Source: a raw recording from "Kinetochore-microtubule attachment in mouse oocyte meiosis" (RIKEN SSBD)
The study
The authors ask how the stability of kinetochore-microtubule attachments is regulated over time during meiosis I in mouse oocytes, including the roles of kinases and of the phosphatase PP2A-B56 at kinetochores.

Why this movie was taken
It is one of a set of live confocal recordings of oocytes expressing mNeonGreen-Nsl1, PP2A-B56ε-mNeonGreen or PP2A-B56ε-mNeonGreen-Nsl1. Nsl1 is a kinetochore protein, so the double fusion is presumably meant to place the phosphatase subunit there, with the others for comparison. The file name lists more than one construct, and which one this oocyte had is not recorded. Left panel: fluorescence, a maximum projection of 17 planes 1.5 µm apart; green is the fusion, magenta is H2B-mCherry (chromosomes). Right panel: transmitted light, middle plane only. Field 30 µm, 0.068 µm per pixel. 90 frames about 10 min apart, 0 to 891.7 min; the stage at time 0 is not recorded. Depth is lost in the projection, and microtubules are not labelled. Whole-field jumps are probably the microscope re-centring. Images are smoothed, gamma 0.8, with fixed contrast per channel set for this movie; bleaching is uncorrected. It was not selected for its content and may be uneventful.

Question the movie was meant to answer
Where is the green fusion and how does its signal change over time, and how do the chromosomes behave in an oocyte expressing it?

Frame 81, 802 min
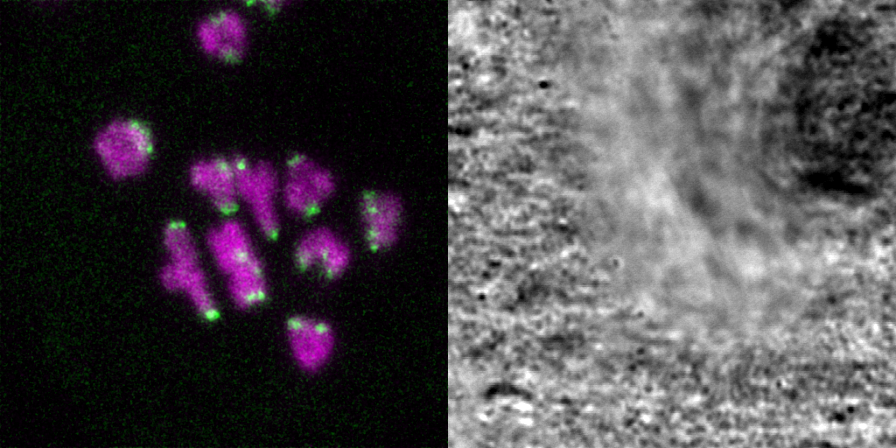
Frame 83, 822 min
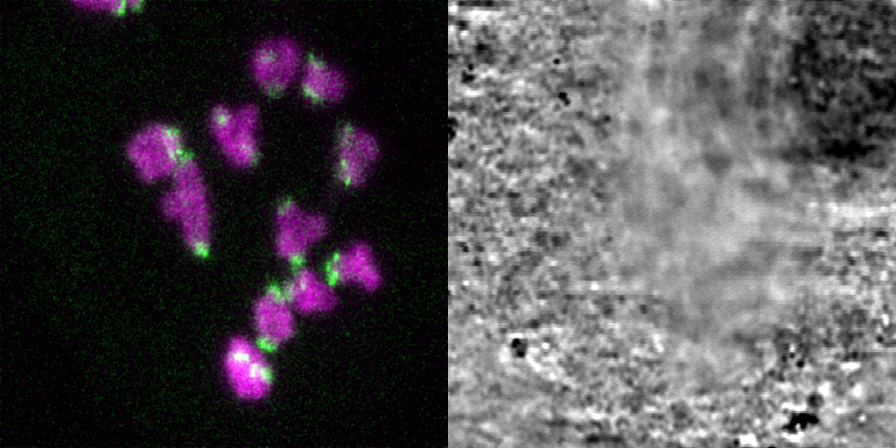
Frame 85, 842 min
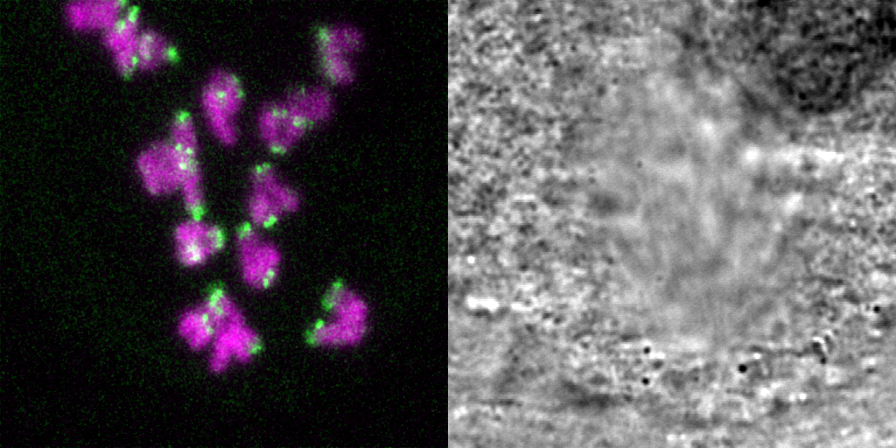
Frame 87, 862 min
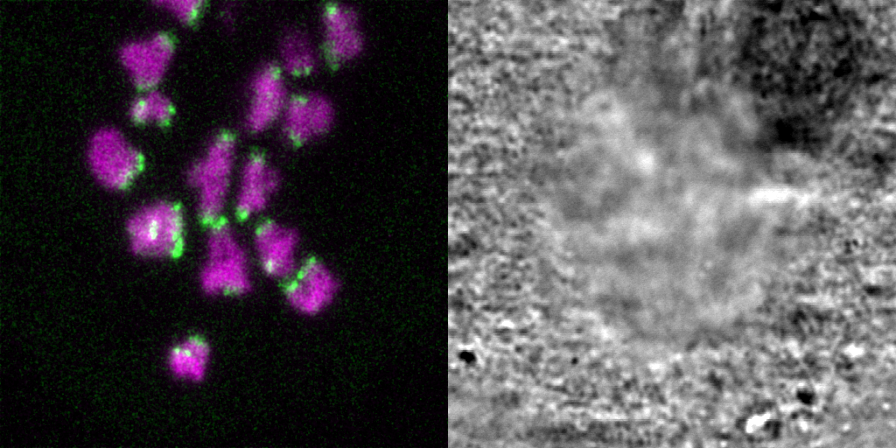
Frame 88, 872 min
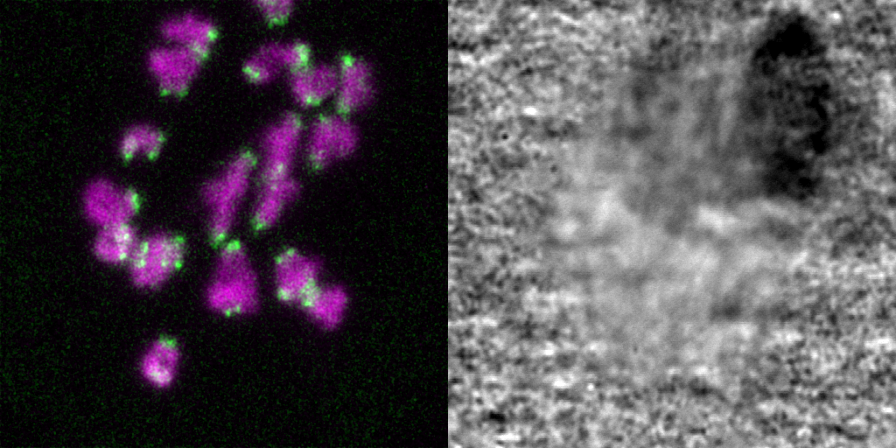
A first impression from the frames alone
Stretched bivalents inside a ring of chromosomes with all kinetochores on their inner face. Seen: one bivalent stays about 5.5-7 µm long for nearly two hours and roughly parallel neighbours join it late, while left-hand and lower chromosomes, including a U-shaped one at 872 min, keep both kinetochore ends facing the group. Two attachment states therefore coexist in one oocyte for a long time. Inference: position in a partly bipolar or multipolar array may decide tension more than the fusion on the kinetochores, since both classes carry bright puncta. The outer ones may be unable to correct one-sided attachments.

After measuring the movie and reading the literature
Late chromosome ring resembles an ordinary early stage
One slow-maturing mouse egg shows, late in the recording, a ring of compact chromosomes mostly facing inward with one long stretched chromosome pair, an arrangement that two sister eggs pass through soon after nuclear breakdown and that closely resembles published descriptions.

What cannot be tested comes first: microtubules, poles and depth are not recorded, the construct is unknown, and chromosome identities are lost at overlaps. So whether outer chromosomes are wrongly attached, stuck, or under no tension is untested.

In mouse oocytes, paired chromosomes (bivalents) first form a belt around a ball-shaped spindle and are stretched as it becomes bipolar (PMC12457643). The first reader saw stretched bivalents inside an inward-facing ring late in this movie and proposed that position sets tension.

Seen in this one oocyte: one bivalent is isolated as stretched in 9 of 12 frames from 79 to 90, with a hand-measured kinetochore span of 5.4-7.1 µm in all 12. Isolated compact objects face inward in 18/29 (frames 79-83) and 37/45 (84-90), more than when green directions are shuffled within frames (10.2 and 16.6).

Several parts do not hold. The stretched bivalent was about 6 µm from the group centre in frames 79-81 and within 3 µm in 4 of 9 measured frames, so it was stretched before it was central. Not all kinetochores face in, and 28 of 73 compact objects in frames 84-90 have no clear side. The long neighbour at frame 88 is two overlapping chromosomes. The same problem removes my own first evidence that chromosomes switch state. Equal green peaks in the two classes (113.0 and 113.4) rest almost on a single bivalent.

Two of two siblings with scorable kinetochores show the same ring early on: L4 59/69 twice, then 16/48 as bivalents stretch; L7 57/60, 35/45, then 12/23. A U-shaped bivalent is there too. The arrangement is therefore also an ordinary early one in these siblings, and lasts about two hours in L4. In the main oocyte it comes about ten hours after the nucleus breaks down (frame 21).

A delayed or impaired prometaphase is my best explanation, at about 65%. One result speaks against delay alone: inward facing is no better than shuffled in frames 28-52 (21/98) and 68-78 (19/37), so here the ring follows the first stretching, while in siblings it precedes most of it. A lasting partly bipolar spindle remains possible.

Projection can shorten tilted bivalents, hide end-on ones and join neighbours into false long ones; it would not by itself make puncta point inward. Display scaling limits the brightness comparison.

The nearest paper opened, PMC12457643, already reports stretched inner and unstretched outer bivalents in weakly bipolar oocyte spindles. Nothing is established here beyond it. The source paper could not be opened.

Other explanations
(1) Lasting multipolar or partly bipolar spindle in which position sets tension (the reader's idea), about 15%. For: very long delay; stretched A is central at the end (1.5-2.2 µm v about 8 µm for compact); published inner/outer difference with weak bipolarity. Against: A was stretched while peripheral; stretched objects in frames 68-78 were no more central than compact ones (9.5 v 7.7 µm).
(2) Some compact chromosomes are bioriented along the optical axis and only look compact, about 15%. For: maximum projection; 28/73 compact objects in frames 84-90 have centred puncta. Against: only 4/73 have centred puncta closer than 1.5 µm, as an end-on bivalent should; the inward-facing ones cannot be explained so.
(3) The fusion holds wrong attachments in place, under 5%: construct unknown, no matched control; not testable.
(4) A dark round body beside the chromosomes obstructs the spindle, under 5%: similar bodies lie near chromosomes in L4 and L7, which bipolarise; not tested further.

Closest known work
PMC12457643 (opened; Mishina et al. 2025, from the laboratory of the source paper's last author): in Kif11-haploinsufficient mouse oocytes with partly bipolar spindles, homologue pairs stretch in the inner region of the equator but not in the outer, and merotelic attachments favour the outer region. It also describes the prometaphase belt (citing Kitajima 2011) and earlier stretching of inner chromosomes in normal oocytes (citing Takenouchi 2024). Same: stretched inner and compact outer bivalents at the end, with delayed division. Different: defined genotype, 3D and spindle analysis; here one oocyte of unknown construct in 2D, with the stretched bivalent first peripheral. Left as new: nothing established; only an unexplained late, out-of-order ring in one oocyte.
PMC7072534 (opened; review): summarises timed, tension-independent PP2A-B56 recruitment; nothing on position in the passages read.
Kitajima 2011 and Takenouchi 2024: not opened, known only through PMC12457643.

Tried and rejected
Exchange of states (tracks B and C): withdrawn, because overlaps can produce the spans. Outer chromosomes being permanently stuck: untested for the same reason. Centrality of stretched bivalents: fails in frames 68-83 and is inconsistent in siblings. Brightness difference: none found, but rests almost on one bivalent and partly saturated display values. Inward facing was checked by shuffling, leave-one-out centroid and three offset cut-offs; it survives for frames 79-90. Segmentation merges touching chromosomes; objects over 14 µm² or at the border were excluded, so counts cover only isolated ones. A check failed on a column name and was rerun as a check.

